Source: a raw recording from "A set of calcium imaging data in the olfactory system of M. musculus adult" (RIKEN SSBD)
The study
In vivo two-photon GCaMP imaging at several levels of the adult mouse olfactory system, comparing activity during nasal airflow (natural breathing, artificial sniffing or continuous flow) and during odors at several dilutions.

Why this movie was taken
It is one trial of a series that also includes guaiacol 1:1000 with periodic airflow and acetophenone 1:100 with continuous airflow. Here the labels indicate acetophenone 1:100 with periodic airflow, one artificial sniff per 0.6 s (odor, dilution and airflow inferred). The signal is thought to come from mitral/tufted cell dendrites in glomeruli (inferred); GCaMP variant not recorded. Both panels show the same 509 x 24 µm strip. Top: raw fluorescence in gray. Bottom: dF/F against the mean of 47-52 s (black no change, red +30%, yellow +80%, white +150% or more, blue -25%, cyan -50%). Each of 207 frames averages 3 scans, 0.106 s apart, covering 47.0-68.8 s of a 76 s recording. Stimulus times are not recorded; odor onset near 54 s is inferred from sampled trials of the series. No motion or bleaching correction; detector offset not subtracted.

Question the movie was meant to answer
Does fluorescence along the strip change with the artificial sniffs or with the odor, and if so where, when and in which direction?

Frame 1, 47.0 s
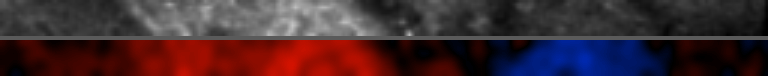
The strip probably crosses several olfactory bulb glomeruli, where the tufted dendrites of mitral and tufted cells receive glutamate from olfactory sensory axons. In mice, each glomerulus collects axons from neurons expressing one odorant receptor type, while periglomerular and short-axon cells shape the input with inhibition. Some sensory neurons also respond to airflow itself, to an extent that varies between glomeruli (PMC13116878), so clean sniffs alone can drive rhythmic activity. GCaMP reports the dendrites' calcium, an indirect and slowed readout of excitation that can also fall when inhibition cuts ongoing firing. The trial probes whether acetophenone adds to, suppresses or reshapes the rhythm set by one artificial sniff per 0.6 s.

Before the inferred odor onset, the dendrites are already uneven in activity. A brightly fluorescent zone about 170 µm wide, large enough for two neighboring glomeruli, sits roughly 20% above its own baseline mean. Beyond a dim gap, a glomerulus-sized domain about 105 µm wide is about 10-15% below its mean. Because this frame belongs to the baseline window, these are departures from each region's average, not odor responses. The opposite signs argue against a uniform brightness change and may reflect different sniff phases or slow drift; local tissue motion remains possible. One frame cannot show a rhythm.

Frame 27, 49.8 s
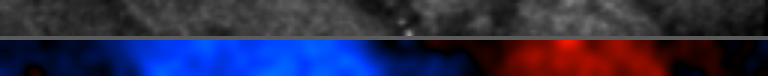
The glomeruli are fluctuating rhythmically before the inferred odor onset, and neighboring territories keep different phases. Dendrites in the broad zone swing from about 20% above their mean to roughly 25% below it by 48.0 s, recover by 48.8 s, and are low again at 49.8 s. The domain beyond the gap does nearly the reverse, ending almost 20% above its mean. The zone's highs and lows fit repeated phases of a 0.6 s cycle, so clean airflow sniffs are the likely driver; in continuous-airflow trials of the same strip the territories show no such rhythm before odor. Tissue at the far end, past this domain, follows a third timing, with peaks of 10-15% that include 47.4 and 49.2 s.

This reversal makes slow drift, left open earlier, an unlikely explanation; fixed landmarks in the gap also argue against lateral motion. Probably the glomeruli differ in sensory-input latency or in how periglomerular inhibition delays firing. Under artificial inhalation elsewhere, mitral and tufted cell latencies varied more than sensory input dynamics could explain (PMC6597857). Because the baseline averages peaks and troughs, the lows may be calcium decay between bursts rather than active suppression.

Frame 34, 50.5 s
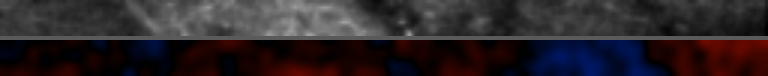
The glomeruli complete one full calcium cycle, still before the inferred odor onset, and its length matches the artificial sniff. The broad zone's dendrites climb from about 25% below their mean to 15-20% above it by 50.0 s, are back low by 50.3 s, bottom out at 50.4 s and rise again by 50.5 s: troughs about 0.6 s apart, with a rise roughly as quick as the fall. Each clean sniff probably delivers one synchronized glutamate burst, followed by calcium clearance.

The domain beyond the gap peaks at 49.8 and again at 50.3 s, and the far end near 49.9 and 50.5 s, so the three territories keep a repeating order. Without sniff times, a half-cycle lead cannot be told from a lag. At 50.2 s the zone's side away from the gap is about 5% above its mean while the rest is near its mean. Over the cycles so far this side trails by only 10-20 ms, a tentative hint of two glomeruli. Axial motion remains possible, but sniff-locked sideways movement is below 0.1 µm and the sharply bounded, staggered territories favor local activity.

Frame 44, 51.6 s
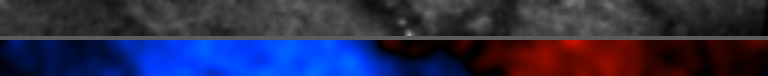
The glomeruli run through almost two more sniff cycles before the inferred odor onset, with their phase differences intact. The broad zone's dendrites peak about 20% above their mean near 50.6 and 51.2 s, then fall to about 27% below it by 51.6 s. The domain beyond the gap is high near 50.9 s, the far end near 51.0 s, and the zone again at 51.2 s. This repeats the earlier order, as expected if each glomerulus locks to the sniff at its own latency, probably set by receptor input and local inhibition. Which one leads is still unknown.

The zone rises from trough to peak in about 0.3 s and takes slightly longer to fall, a nearly symmetric wave. A brief synaptic burst blurred by calcium clearance and GCaMP decay could produce this, but the sampling is too coarse to separate their speeds. The zone moves almost as one, giving little new support for two separately timed glomeruli.

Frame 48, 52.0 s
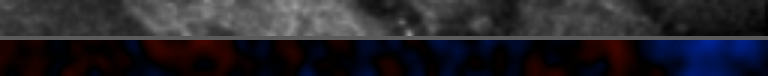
The glomeruli run through another sniff-locked burst before the inferred odor onset. Dendrites beyond the gap are about 15% above their mean at 51.6 s, the far end peaks at 51.7 s, and the broad zone at 51.8-51.9 s, about 0.6 s after its last peak. This repeats the earlier order, so each territory's sniff latency appears stable, probably reflecting its sensory input and local inhibition.

The zone's dendrites climb from roughly 27% below their mean to almost 20% above it in 0.2 s, fitting a synchronized glutamate burst. Their fine strands brighten in place, arguing against lateral motion. Beyond the gap, fluorescence falls to about 10% below its mean over the same 0.2 s. Calcium there can therefore clear quickly, and slow GCaMP decay is not a general limit; whether inhibition hastens the fall is unknown.

Tissue on the gap's far side also rises briefly by 5-10% at 51.7 s, suggesting a smaller compartment with its own timing. By 52.0 s the zone is back near its mean while the far end reaches its trough.

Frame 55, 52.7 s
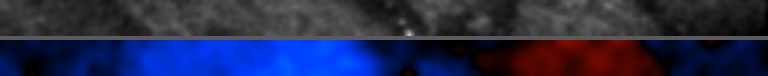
The glomeruli repeat the sniff-locked sequence, with no new response before the inferred odor onset. Dendrites beyond the gap peak at 52.1 s, the far end at 52.2-52.3 s, the broad zone at 52.4 s, and the domain beyond the gap is high again at 52.7 s. Most of these frames follow the baseline window, yet the swings are about as large as before, so the averaged reference still describes the clean-air rhythm.

The zone's dendrites jump from about 24% below their mean to 5% above it in one 0.1 s step, as expected for synchronized glutamate input. They peak at about 20% and are back at 24% below within 0.3 s. Rise and fall remain similar in speed, so calcium clearance does not noticeably outlast the cycle.

Tissue on the gap's far side rises weakly again at 52.3-52.4 s, 0.6 s after its last rise, and is back at its mean by 52.5 s while the zone is still high. That supports a separately timed compartment over simple spillover, probably with its own receptor input, although its swing of only about 4% could include stray light from its neighbors.

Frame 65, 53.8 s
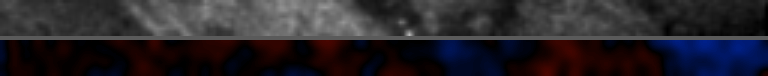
The glomeruli complete two more sniff-locked cycles with no added response, so the odor has probably not yet reached the receptor neurons in effective amounts. The broad zone's dendrites reach similar highs of about 20% above their mean at 53.0 and 53.6 s, one sniff period apart, and are back near the mean by 53.8 s. The domain beyond the gap stays roughly opposite, high at 53.2-53.3 s and about 10% low at 53.0 and 53.6 s, so their relative timing holds.

At 53.5 s the far end is about 13% above its mean and the tissue on the gap's far side is weakly raised, while the zone is still below its mean. By 53.8 s both have fallen below their means as the zone passes through its own. This strengthens the case for separate timing, perhaps earlier receptor input. However, the gap's far side is also slightly raised at 53.0 and 53.6 s, so it partly overlaps the zone's peak, and some stray fluorescence from the zone may contribute.

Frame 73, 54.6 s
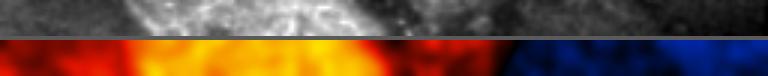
Acetophenone has probably begun to drive the broad zone's dendrites, giving the first excitation clearly beyond the clean-sniff rhythm. They reach a usual sniff peak of about 20% above their mean at 54.2 s but dip only 5-10% below it at 54.4-54.5 s, where clean air would have taken them down by about a quarter. They then jump to almost 70% above it by 54.6 s, about 0.1 s ahead of the steep part of a clean burst; one sniff earlier, at 54.0 s, they were well below their mean. Probably this inhalation carried enough odor for receptor neurons to release more glutamate and to release it sooner than airflow alone does.

The domain beyond the gap still follows its sniff rhythm, with highs near 53.9 and 54.4 s, and is about 5% below its mean at 54.6 s, so only the zone and tissue near it have responded so far. The far end, mildly raised at 54.1 s, is about 12% low at 54.6 s, when its next sniff peak is due; inhibition or a weak sniff could explain that. Tissue flanking the zone rises about 20%, through its own input or stray fluorescence. The zone's strands brighten in place, arguing against lateral motion, but one burst cannot show persistence.

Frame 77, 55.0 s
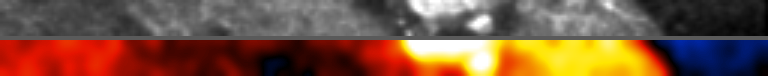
Acetophenone's excitation has now spread to several glomerular territories, each with its own time course. The broad zone's dendrites peak first, about 85% above their mean at 54.7 s, nearly 0.1 s before a clean-sniff peak was due, and are within 10% of it by 55.0 s, so their drive is a single sniff-sized burst. The small compartment on the gap's far side jumps to about 100% at 54.7 s, and its brightest part then stays near or beyond 150%, as does a stationary spot about 12-15 µm wide, possibly a juxtaglomerular cell body, by 54.9 s. It probably receives stronger or longer receptor input.

The domain beyond the gap climbs more slowly, from about 5% below its mean at 54.6 s to just over 80% above it at 55.0 s. The climb starts in what would be the falling half of its clean-sniff cycle and peaks close to its usual phase, so it probably answers the same inhalation at its own longer latency. The zone's near flank stays about 30% raised as the zone falls, weakening stray fluorescence as its sole cause.

The far end stays 10-12% low and misses its peak expected near 54.7 s. That is scarcely deeper than its clean-sniff trough, so lost sniff drive could suffice here. In continuous-airflow trials, however, acetophenone takes this tissue about 12% below a steady level, which favors active suppression, perhaps lateral inhibition.

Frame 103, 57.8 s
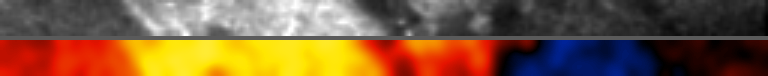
Acetophenone now drives repeated, sniff-locked bursts, and the glomeruli diverge in how well they sustain them. The broad zone's dendrites burst to 90-100% above their mean once per sniff from 55.3 to 57.7 s, without obvious weakening, and fall only to about their mean between bursts, so some calcium or ongoing drive carries over. Each burst also comes about 80 ms earlier in the sniff cycle than in clean air. Guaiacol trials show a similar advance, so it is not specific to acetophenone; stronger receptor drive probably reaches threshold sooner.

The domain beyond the gap still alternates with the zone, but its peaks fade from about 80 to 65, 60, 55 and 40% by 57.5 s. The compartment on the gap's far side and its bright spot step down with each sniff, from near 150% to peaks of about 60-75%. Receptor adaptation or growing glomerular inhibition could explain both declines; bleaching alone would not spare the zone. In other work, glomerular habituation after prolonged odor was traced to reduced peripheral input (PMC4585128).

The far end stays about 10% low until 55.5 s, missing a second sniff peak, then peaks at 10% above its mean by 55.7 s and 25-30% by 56.3-56.9 s, so its suppression is transient. Tissue on the zone's outer flank holds a steady 30% rise with almost no sniff rhythm, unlike in clean air, suggesting sustained excitation separate from the zone's bursts.

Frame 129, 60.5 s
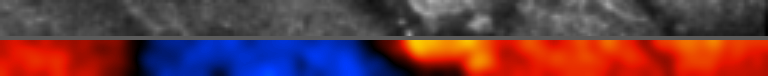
Acetophenone's drive has settled into a split rhythm, with the glomeruli taking turns within each sniff. The broad zone's dendrites burst to about 85-95% above their mean on every sniff up to 60.1 s, so receptor drive is still not visibly weakening. Between bursts they return only to within about 7% of their mean, never to the 25% lows of clean air. At 60.5 s they are already about 18% below it and still falling as the next burst falls due, an early sign that the drive may be changing.

The far-gap compartment and its spot peak about 50-60% above their mean at 59.2 and 60.5 s but are only about 20-25% up when the zone is high. The domain beyond alternates similarly, from 35-40% above to almost 10% below its mean. Its peaks no longer shrink from sniff to sniff, so its decline has leveled off near 40%, still above its clean-sniff peaks of about 15%.

The far end now peaks at about 30-35%, well above its clean-sniff highs and roughly 150 ms earlier in the sniff cycle, favoring delayed excitation over release from inhibition alone. The zone's outer flank stays 25-30% raised with little rhythm.

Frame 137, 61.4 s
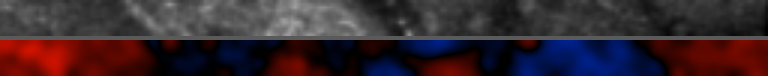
Acetophenone's burst-like drive to the broad zone has abruptly failed, probably because the odor pulse ended, although its offset was not recorded. The zone's dendrites show no burst near 60.7 s, one sniff after the 60.1 s high. They sink smoothly to about 40% below their mean by 61.1 s, deeper than any clean-sniff trough, then climb back near the mean by 61.4 s.

The domain beyond the gap is high at 60.5 s, near its mean at 60.9 s and about 16% above it at 61.1 s, and the far end peaks at 60.5 and 61.2 s, so sniffs were probably still delivered. Local inhibition or adapted receptor input could have silenced the zone. A merely missed burst is a weaker explanation: under continuous airflow, where there are no clean-air bursts to miss, the zone also falls about 30% below its steady pre-odor level when its odor bursts stop.

The far-gap compartment and its spot fall from about 50-60% above their mean to within 10% of it by 61.0 s without rebounding. The zone's flank away from the gap stays about 25-30% raised throughout the zone's dip, so it must have its own slower activity rather than stray fluorescence.

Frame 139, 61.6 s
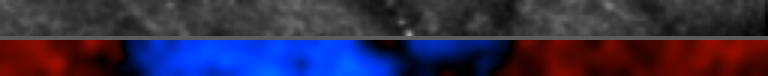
The broad zone's dendrites are probably locked to the sniff again, but with a burst too weak to match even clean air. They only reached their mean at 61.4 s, then fell almost together to about 10% below it by 61.5 s and 25% below it by 61.6 s, heading for a trough roughly one sniff after that of 61.1 s. Clean-sniff bursts reached about 20% above the mean, so a single missed burst no longer seems a full explanation. Lingering inhibition or adapted receptor neurons could reduce the drive, but these cannot be separated here.

The domain beyond the gap turns from about 10% below its mean to 10% above, about on schedule after its 61.1 s high, supporting continued sniffing. The far end stays 10-15% raised, while the zone's outer flank eases from almost 20% to about 13% above its mean. The far-gap compartment dips below its mean, by 10-15% in its formerly brightest part, as its odor excitation ends.

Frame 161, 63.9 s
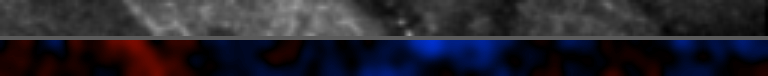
The broad zone's dendrites rebuild their clean-sniff rhythm over about three sniffs, so the loss of drive after the odor response was brief. Their peaks grow from about 16% above their mean at 62.0 s to 21% at 62.6 s and 30% at 63.2 s, while their troughs shrink from 34% below it at 61.7 s to 25-30%. The stepwise growth suggests that adapted receptor input or lingering inhibition, if responsible for the weak burst near 61.4 s, fades over one to two seconds. The domain beyond the gap again moves oppositely, from about 10% below to 10-20% above its mean.

The far-gap compartment does not simply return to baseline: its formerly brightest part stays about 10-20% low through the zone's highs and lows, and its spot 5-10% low. This local after-response depression suggests continuing inhibition or reduced receptor input, although focal bleaching remains possible.

The far end's peaks ease from about 24% above its mean at 62.3 and 63.0 s to 16% at 63.6 s, while the zone's outer flank decays to its mean. Both suggest a slower fading of odor-evoked excitation.

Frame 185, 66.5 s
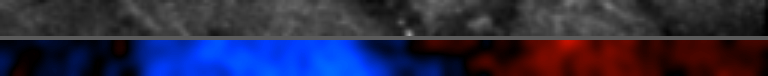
The glomeruli have settled back into the clean-sniff rhythm, but the broad zone's bursts are larger than before the odor. Its dendrites peak about 30-35% above their mean on successive sniffs at 64.4, 65.0, 65.6 and 66.1 s, against about 20% in clean air before the odor, and still drop to roughly 25% below it by 66.5 s. Receptor input has clearly recovered, and with troughs unchanged a simple rise in background fluorescence is unlikely; the bursts themselves seem stronger, through more receptor drive or less inhibition. The zone's outer margin also stays about 10% above its mean. The domain beyond the gap again moves oppositely, about 13% low at the zone peaks and 13% high at 66.5 s.

At nearly the sniff phase sampled at 63.5 s, the far end has eased from about 14% to 7% above its mean by 66.5 s, and the zone's outer flank is near its mean, supporting slowly decaying excitation. The far-gap compartment's formerly brightest part, still about 9% low at 65.2 s, is slightly above its mean by 66.5 s. This weakens the focal bleaching left open earlier and favors reversible inhibition or receptor adaptation.

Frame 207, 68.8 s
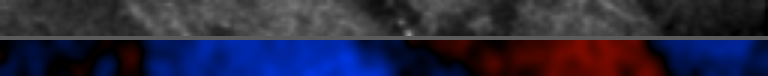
The glomeruli end the movie in a regular clean-sniff rhythm, with one after-effect of acetophenone still present: the broad zone's bursts remain enlarged. Its dendrites swing from about 25% below their mean to about 30% above it on each sniff, for example at 66.8 and 68.0 s, while their pre-odor peaks were near 20%. A second acetophenone trial ends the same way, whereas guaiacol trials leave smaller bursts, so the change probably depends on the odor rather than on time alone. The zone's timing has also not fully returned: its bursts still come about 40 ms earlier than before the odor. The domain beyond the gap still takes the opposite phase, about 12-15% high at 67.7 and 68.8 s.

The far end again spans roughly 10% above to 10% below its mean, peaking near 67.2 s and low by 68.8 s, so little of its slow odor-evoked excitation remains. The far-gap compartment stays within about 5% of its mean, which further favors reversible depression over bleaching.

At 66.9 s the zone's side away from the gap is slightly more active than the rest, as at 50.2 s. Its outer margin is still about 10% raised between and during bursts, so this adds little support for two glomeruli.

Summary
The strip probably crosses several olfactory bulb glomeruli, where mitral and tufted cell dendrites receive receptor-neuron glutamate shaped by local inhibition. From 47.0 to about 54 s, dendrites in the broad zone swing from about 25% below to 20% above their mean every 0.60 s, matching the artificial sniff. The domain beyond the gap is nearly opposite, and the far end keeps a third timing.

Near 54.6 s acetophenone probably adds excitation. The broad zone bursts to 85-100% on every sniff from 54.7 to 60.1 s, about 80 ms earlier in the cycle than in clean air. The far-gap compartment reaches about 150% in its brightest part at 54.8-55.0 s, then declines. The domain beyond the gap reaches just over 80% at 55.0 s, later settling to sniff-phased highs of 35-40%. The far end first loses its sniff peaks, staying about 10% low until 55.5 s, then rises to 30-35%. The zone's outer flank holds a steady rise near 30% with little rhythm.

Around 60.7 s the zone's bursts fail, and it falls to about 40% below its mean at 61.1 s. Its rhythm rebuilds by 62.0-63.2 s, and slower after-effects elsewhere fade by about 66 s, but the zone's bursts stay enlarged, about 30% above the mean, to the end.

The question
Yes: dendritic calcium changes with both rhythm and probable odor, although neither sniff nor odor times were recorded. The sniff-period rhythm appears in all three main territories before odor and returns afterward, with swings both above and below the mean. It is absent before odor in two continuous-airflow trials of the same strip, so pulsed airflow is its likely driver. The odor-period change is mainly excitation: the broad zone at 54.6-54.7 s, the far-gap compartment at 54.7 s and the domain beyond it by 55.0 s. The far end is about 10% low first, then peaks above its mean from 55.7 s. A second trial of the same condition repeats these changes. Staggered, sharply bounded territories and sniff-locked sideways movement below 0.1 µm argue against whole-field motion, though axial motion remains possible. No odor-free blank was available.

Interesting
1. The broad zone's bursts stay near 85-100% from 54.7 to 60.1 s, while the far-gap compartment's brightest part drops from about 150% to peaks near 60%. Glomeruli may differ in receptor adaptation or inhibition. The divergence is clear here, its cause unknown; elsewhere, glomerular habituation after long odor exposure was traced to reduced peripheral input (PMC4585128). Imaging receptor terminals and dendrites together, with GABA receptors blocked, would help separate these.

2. The zone misses its burst near 60.7 s and responds only weakly near 61.4 s, and the far-gap compartment's formerly brightest part stays 10-20% low until about 64.5 s. The zone's post-odor drop also occurs in five other trials, including continuous airflow, where it falls about 30% below a steady baseline, so a skipped sniff is not needed. Lingering inhibition or receptor adaptation could explain both. Confidence in the drop is high, in its cause low. Recorded valve times and varied odor duration would test it.

3. The far end dips, then is excited, and is still raised at 62.3-63.5 s. The same sequence occurs in the other three acetophenone trials, and under continuous airflow the dip goes about 12% below a steady level. This may be early lateral inhibition followed by delayed input. Confidence is high for the sequence, low for inhibition. A concentration series with glutamate imaging and local GABA blockade could test it.

4. After the odor, the zone's clean-sniff peaks are about half again as high as before, with unchanged troughs. The second acetophenone trial agrees, while guaiacol trials go the other way. Confidence is moderate; longer recordings would show how long this lasts.

